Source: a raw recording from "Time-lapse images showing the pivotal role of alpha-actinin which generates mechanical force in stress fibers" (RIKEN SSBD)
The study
The authors reduce the actin crosslinker alpha-actinin in mouse C2C12 myoblasts with an shRNA against all four isoforms (a knockdown, not a knockout) and compare them with cells expressing a non-targeting shRNA. The collection holds confocal movies of stress fibers, FRAP of GFP-actin, and phase-contrast migration movies on glass or 2.3 kPa polyacrylamide gel.

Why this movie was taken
It is one of several single-cell migration recordings, here knockdown cells on glass, to be compared with controls and with the soft gel. Cells were seeded sparsely on fibronectin-coated glass and grown overnight. Single panel; grey is phase contrast (Nikon BioStation IM, 37 C, 5% CO2), with no fluorescence, so actin and alpha-actinin are not shown. 25 frames, 10 min apart, 0 to 240 min; 0.441 µm per pixel, field 353 x 265 µm. No stimulus or drug is recorded. Seven focal planes 2 µm apart were taken; the sharpest overall is shown throughout. Contrast is fixed, so bright halos can clip; there is no drift or background correction. Whole-field brightness changes are probably instrumental, and stationary blurred rings or shading probably out-of-focus material or optics (both inferred).

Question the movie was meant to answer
How do single alpha-actinin knockdown myoblasts move and change shape on glass over four hours, and does this differ from control cells?

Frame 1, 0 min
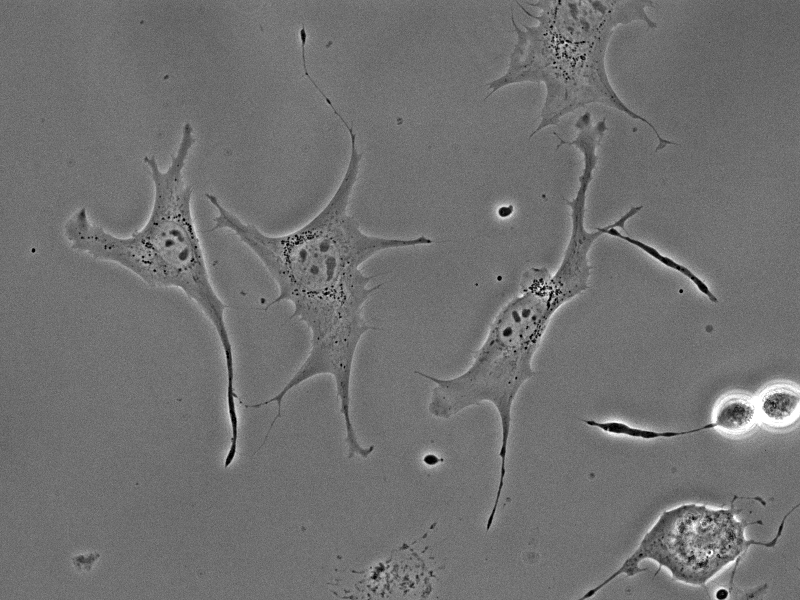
These C2C12 myoblasts crawl by pushing out actin-rich protrusions, gripping fibronectin through integrin adhesions, pulling with myosin II and releasing the rear. Alpha-actinin normally crosslinks actin filaments in stress fibers and helps couple actin to adhesions, so its depletion tests whether cells can still coordinate protrusion, traction and tail release on rigid glass. Neither actin nor residual alpha-actinin is visible here, and the effect can only be judged against control cells.

At the start, most cells are well spread but pulled in several directions. Their edges curve inward between pointed, presumably anchored tips, which suggests that tension remains despite the knockdown. Several cells trail long, thin, beaded processes, probably tails whose adhesions have not let go. The central cells have flat nuclei with dark nucleoli, and phase-dense granules, probably vesicles or lipid droplets, clustered around them. One elongated cell has a broad lobe at one end and a thin tail nearby, so its direction of travel is not yet clear.

Toward the right, two adjoining rounded, strongly refractile cells are probably daughters of a recent division, though detached or dying cells remain possible; one still connects to a thick process. The thick, coarsely granular cell below them may be stressed. Motion cannot be judged yet.

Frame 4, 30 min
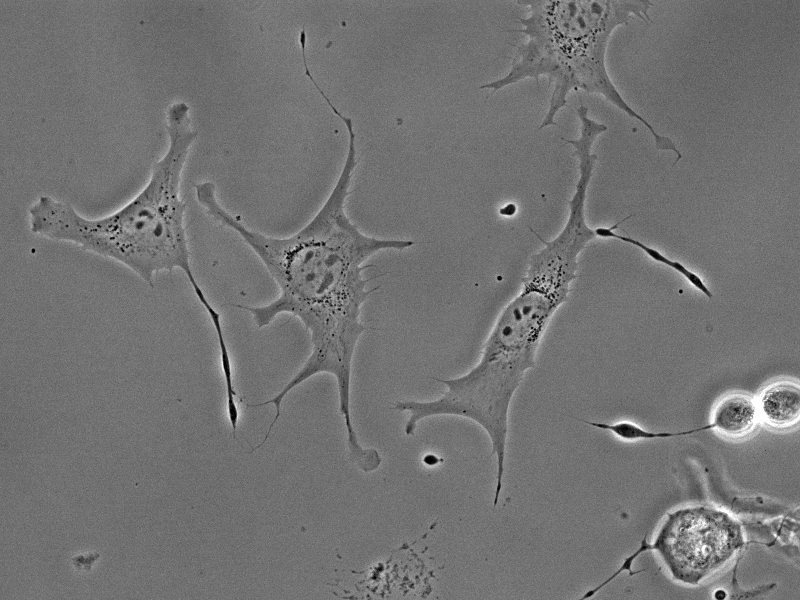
The leftmost myoblast is now migrating. Its nucleus advances roughly 15 µm away from the tail, two lobes spread ahead, and the tail tip follows by a similar distance. Protrusion, traction and rear release can therefore still work together in this cell, although its tail is drawn into a thin strand, probably because adhesions there let go slowly.

The central cell stays put: its nucleus barely shifts while some tips fan out and one side process steadily shortens, as if competing protrusions cancel out. The elongated cell extends its broad lobe and withdraws the nearby tail about 10 µm, yet its nucleus hardly moves. Its opposite tip narrows, then spreads again by 30 min.

The coarsely granular cell pulls its broad flank into a thin strand and rounds up, suggesting adhesion loss or contraction; the blurred streaks beside it are probably floating debris, not protrusions. The refractile pair shows no respreading, which leaves its origin open: in another knockdown recording one of two daughters seen to divide stays round for over an hour, still beside a thin process left from before mitosis. Cytoplasm in this pair's attached process gathers into a swelling.

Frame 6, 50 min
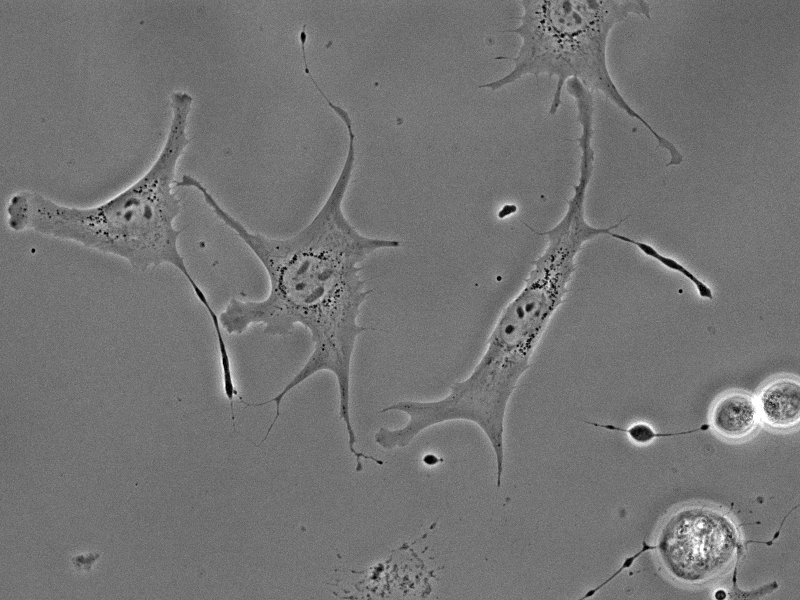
The leftmost myoblast keeps its polarity: its leading lobe extends about 10 µm, the nucleus follows by a similar distance, and the tail shortens by about 15 µm. Protrusion, traction and rear release therefore remain coupled.

The central cell's balance is tipping. One side protrusion widens into a ruffled lamella while the far fan collapses into thin branches, probably after losing adhesion, and the nucleus shifts about 5 µm toward the new lamella. Another tip reaches the neighbour's flank. The elongated cell still pulls at both ends: its lower lobe advances and the nearby tail retracts, while the opposite arm lengthens to meet the cell above, leaving the nucleus almost stationary.

The granular cell rounds further, leaving beaded retraction fibres. Mitotic rounding is possible, but its large size and coarse interior favour stress or detachment. On the refractile pair's process, the swelling becomes nearly spherical and its connecting strand thins; separation from the cell body is possible, but the halo hides the junction.

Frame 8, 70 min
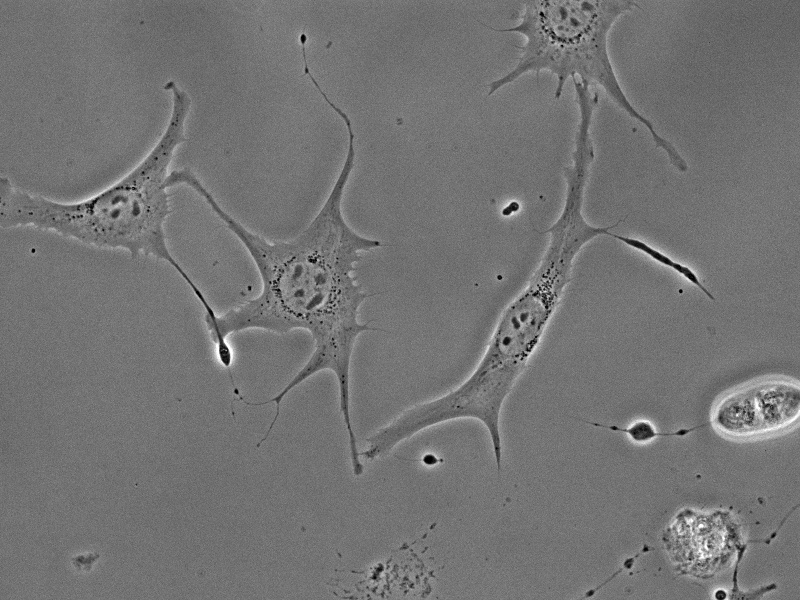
The coarsely granular cell has probably died. Its halo weakens by 60 min, and by 70 min the cell is a smaller, ragged, granular mass with almost no halo, as expected if the membrane ruptured and dense cytoplasm leaked out. This argues against mitotic rounding. Whether knockdown contributed cannot be judged from one cell.

The refractile pair changes abruptly after 60 min: the notch between the two bodies vanishes and one smooth oval outline encloses two granular masses with a bright zone between them. If these are unseparated daughters, furrow regression into one cell would explain this, and two daughters in another knockdown recording merge their outlines just as abruptly. Tight compaction of two separate cells remains possible, because phase contrast cannot show whether a membrane still divides them.

The leftmost myoblast keeps migrating: its nucleus advances about 6 µm, its front leaves the field, and its tail retracts about 17 µm, gathering cytoplasm into a bulb above a thin strand. The elongated cell's upper arm pulls back by 60 min, then re-extends to its neighbour. Its forked lower lobe consolidates and meets the central cell's tip, and the nucleus slides about 5 µm toward that lobe, so the lower end briefly wins the contest. The central cell's lamella narrows at the leftmost cell's tail, and its nucleus barely moves, so its earlier polarization stalls.

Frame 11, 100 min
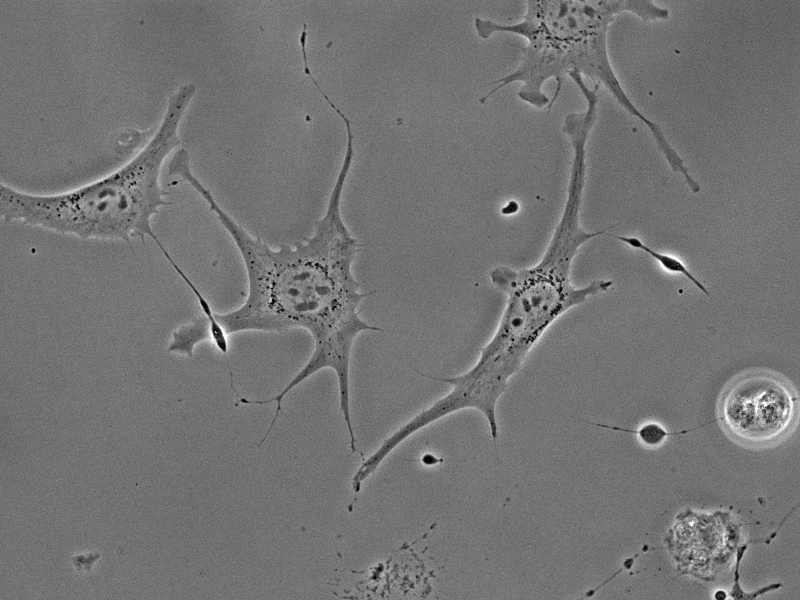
The elongated cell's long stalemate breaks. Its nucleus moves roughly 9-10 µm toward the upper arm, new lamellae emerge beside it, first on one flank (80 min) and then on the other (90 min), and the short lower tail retracts about 12 µm. The lower lobe, which earlier looked like a front, narrows although its tip still advances, so that end probably now acts as an anchored rear. Actin-driven protrusion can evidently restart near the cell body, but a lasting new polarity is not yet established.

The central cell stays put, although its lamella re-expands past the leftmost cell's tail. That neighbour advances only about 6 µm; its tail strand stretches because the tip follows more slowly. The upper cell broadens several spikes into small fans.

The refractile pair, now within one outline, compacts into a near-sphere by 90 min, with a bright zone still separating two granular masses; rising cortical tension around a single reunited cell, or tight adhesion between two, could explain this. The tethered swelling persists. The granular remnant stays inert, supporting death.

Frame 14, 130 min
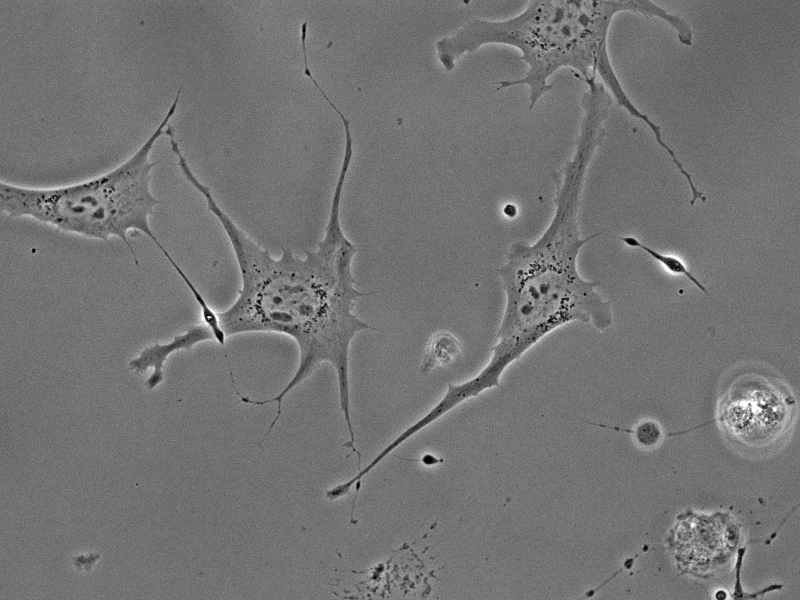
The elongated cell consolidates its new polarity. Its upper arm widens into a ruffled sheet against the cell above, a flank process spreads into a fan-shaped lamella, and the nucleus advances about 7 µm, while the lower body drains into a thin strand and loses its side spike. That strand's tip still creeps at least 10 µm outward, so the rear is stretching rather than releasing. The upper cell drives one fan-tipped process about 20 µm outward.

The central cell finally shifts: its nucleus moves roughly 7 µm toward the lamella, which reaches about 18 µm farther before turning ragged. That nucleus is also rotating; its nucleoli now sit about a quarter turn from where they began, probably because the cytoskeleton of the competing arms pulls on it unevenly. The leftmost nucleus advances another 10 µm, but its tail tip hardly moves, so rear release now lags.

The refractile pair is probably dying: its two granular masses stay distinct, but its outline loosens at 120 min and bulges into pale, bleb-like contours by 130 min. The tethered swelling rounds and loses phase density in parallel, probably through water entry or leakage, perhaps along a shared cytoplasmic connection.

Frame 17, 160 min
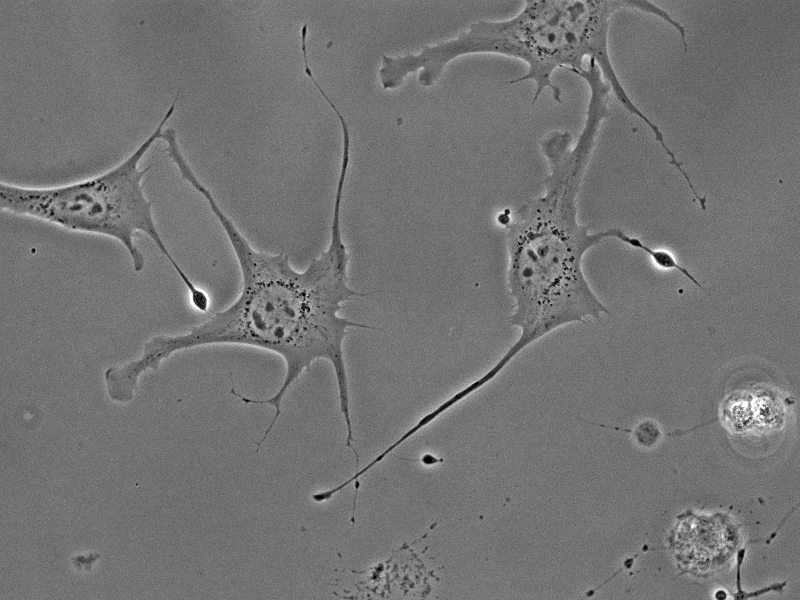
The elongated cell sustains its new direction. Its nucleus advances about 16 µm toward the upper arm while the lower body drains into a thin strand whose tip still creeps about 5 µm outward, so the rear remains unreleased. Its flank lamella collapses to a point with retraction fibres. A nearby process extends along a pre-existing fine thread to a spindle-shaped body, probably a cell fragment; the body's swelling shifts about 5 µm toward the cell, possibly under traction.

The leftmost cell's delayed rear release arrives abruptly between 140 and 150 min: the tail recoils roughly 14 µm into a rounded bulb, although its nucleus barely advances. The central nucleus moves about 9 µm toward its lamella, which narrows, then regrows, and it turns by nearly 50 degrees, so the forces on it are still being rearranged. The upper cell extends its process about 25 µm farther.

The refractile pair's two granular masses stand out more clearly while pale blebs persist around them, and the tethered swelling's halo fades, consistent with death.

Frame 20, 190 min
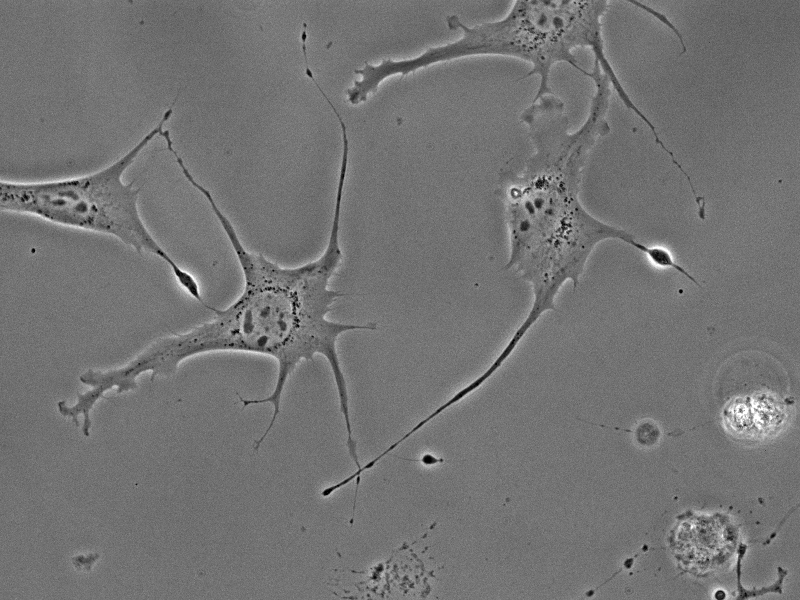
The elongated cell remains polarized as its rear begins to yield. Its nucleus advances about 20 µm toward the upper cell, fastest before 170 min and slower thereafter. The front lamella turns ragged, then regrows and reaches the upper cell's spikes. As the cell passes, its flank meets a two-lobed refractile particle that had lain loose beside it, and by 190 min the particle rides over the cell edge, so it has probably stuck to the membrane. The long tail tip, which had been creeping outward, slips about 4 µm inward, suggesting its adhesions are weakening. Its side process thickens and connects to the spindle-shaped body, but fusion cannot be established.

The central cell polarizes more clearly: its lamella advances roughly 25 µm before forking, the nucleus follows about 6 µm, and the arm touching the leftmost cell drains into a beaded strand. The leftmost cell's tail bulb is drawn forward about 10 µm, trailing a thin thread, as its nucleus advances about 6 µm.

On the refractile pair, one large pale bleb persists while the opposite one vanishes. Ballooning of the membrane away from the underlying cortex would explain this and supports death.

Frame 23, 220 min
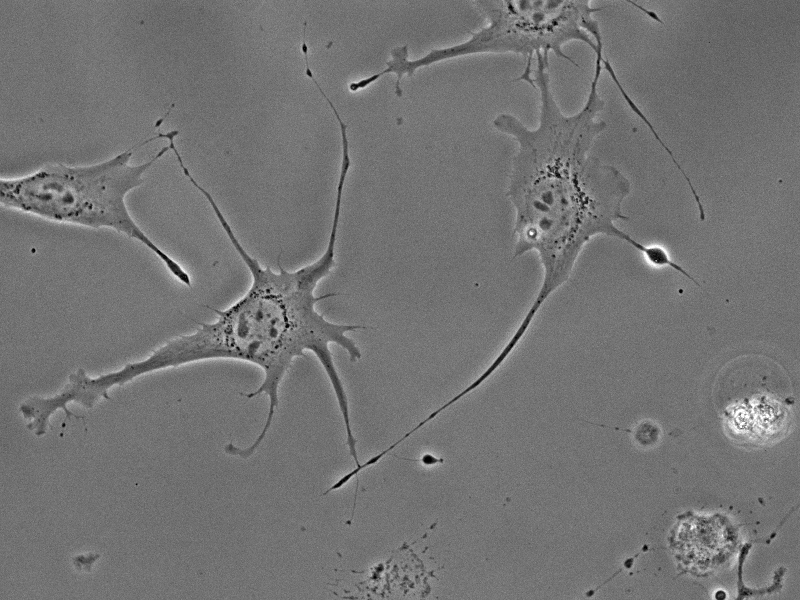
The elongated cell's single front has split up. The broad sheet against the upper cell thins into narrow strands as a blunt lobe grows from its base, and by 220 min a smooth lamella opens on the opposite flank. The nucleus stops advancing and shifts about 6-8 µm toward that flank, so actin assembly has probably been redirected. The long tail tip stays essentially in place, so the small slip noted at 190 min did not lead to release. The refractile particle picked up at the flank travels about 18 µm rearward past the nucleus between 190 and 210 min, probably bound to the upper surface and carried by retrograde actin flow; uptake into the cell is possible, but phase contrast cannot tell.

The central cell remains polarized. Its lamella gains about 17 µm, mostly after 200 min, but the nucleus follows only 3-4 µm while other edges keep protruding and the anchored arms hold.

The leftmost nucleus advances about 8 µm; its upper arm withdraws, leaving thin strands, and its tail bulb flattens. The upper cell's ruffled tip collapses into a thin, dense strand with a new fan behind it, probably after losing adhesion.

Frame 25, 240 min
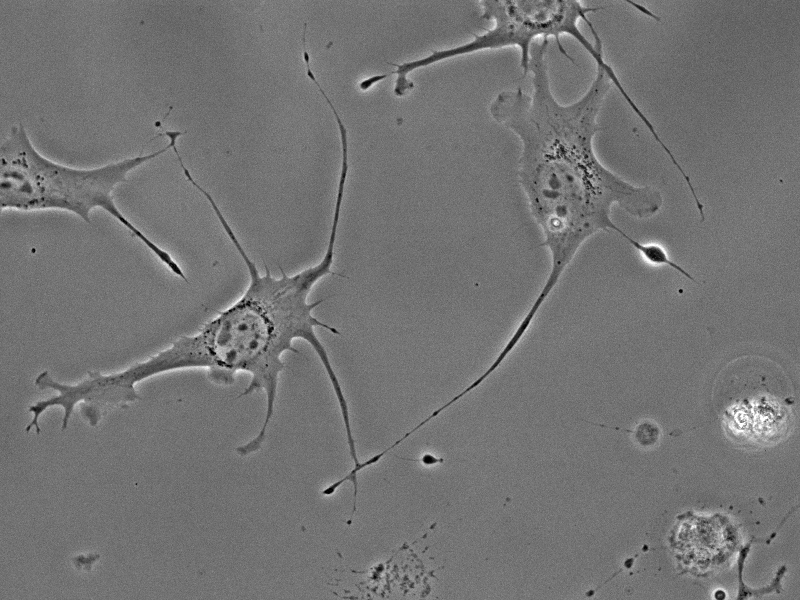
The leftmost myoblast speeds up while its rear stays attached. Its nucleus advances about 17 µm, mostly after 230 min, but the tail tip follows only about 4 µm. The upper arm is drawn into a taut taper still linked to the central cell's tip, so it is probably stretched rather than newly extended.

The central cell's nucleus catches up about 9 µm toward its lamella. Its opposite flank fan collapses to a thin strand, consistent with stronger polarity, yet the front itself splits into narrow branches as small ruffles open behind it.

The elongated cell re-establishes its upper front: two arms thicken against the upper cell and the nucleus advances about 8 µm, while the flank lamella becomes ragged, then extends as a compact lobe. Its tail tip remains anchored. The dying cells barely change.

Over four hours, the surviving knockdown cells still protrude, pull and translocate on glass, but with competing fronts and often delayed tail release. Two non-targeting control recordings also show several lamellae per cell and long, unreleased tails, so these features alone do not mark alpha-actinin loss; a difference in their frequency would need many cells.

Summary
Myoblasts move by pushing out actin-rich protrusions, gripping fibronectin through adhesions, pulling with myosin II and releasing the rear. The three surviving cells that stay largely in view did all of this with imperfect coordination. The leftmost cell was polarized by 30 min, and its nucleus travelled about 75 µm in four hours. Its tail was drawn into a thin strand that lagged, recoiled about 14 µm at 140-150 min, then lagged again.

The elongated cell was pulled at both ends until about 70 min, when its nucleus had slipped toward the lower lobe. New lamellae then opened at its flanks (80-90 min) and its nucleus moved about 60 µm net toward the upper arm, but its old lower front became an anchored tail about 150 µm long. The central cell was held by competing arms, shifted from about 130 min and ended nearly 50 µm from its start; its nucleus rotated by almost half a turn on the way.

Other cells probably died: a granular cell that rounded by 50 min and collapsed by 70 min, and a refractile pair that merged its outlines at 70 min and blebbed from about 130 min.

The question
The movie answers the first half partly and the comparison only weakly. Knockdown cells on glass still protrude, hold tension and translocate, with net nuclear displacements of roughly 12-19 µm per hour. They change shape by switching between competing fronts and by stretching tails. The 0, 130 and 240 min frames show the elongated cell's reversal and unreleased tail; 50 and 190 min show the central cell's slow polarization.

In two non-targeting control recordings, five nuclei moved between about 16 and 110 µm in four hours, three of them less than 25 µm, and cells also showed several lamellae and a beaded tail over 170 µm long. This movie's speeds and tails lie within that spread, so they cannot be assigned to the knockdown. Fibroblasts lacking alpha-actinin-4 did form several tail-like structures without a dominant protrusion and migrated slowly [PMC2978680], so a shift in frequency remains plausible and needs many cells per condition. Phase contrast shows neither knockdown level, adhesions nor stress fibers.

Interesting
1. Cytoplasm gathers into beads in thin processes: the refractile pair's process becomes a sphere (0 to 130 min), and the leftmost tail forms a bulb. Membrane tension may exceed what adhesion or cortex resists. Control tails bead too, so a link to knockdown is a guess. Compare bead frequency in controls and after alpha-actinin rescue, imaging actin and membrane.

2. The refractile pair may be a failed division. Its two bodies come within one outline between 60 and 70 min, and in another knockdown recording daughters seen to divide merge in the same way about 90 min later. Furrow regression would fit, but I cannot exclude two compacted cells. The pair then blebs, and one large pale bleb persists to 240 min without retracting, as if membrane had separated from cortex. Label nuclei, membrane and actin, add propidium iodide and annexin V, and count binucleation and death in controls.

3. The elongated cell connects to a spindle-shaped body, probably a cell fragment, which shifts about 9 µm toward it between 130 and 240 min. Traction is plausible; continuity or fusion is uncertain. Its surface also seems to carry a loose particle about 18 µm rearward (190-210 min), as retrograde actin flow would. Photobleaching of a membrane label across the junction, cutting the thread, and tracking surface beads in controls would test these.

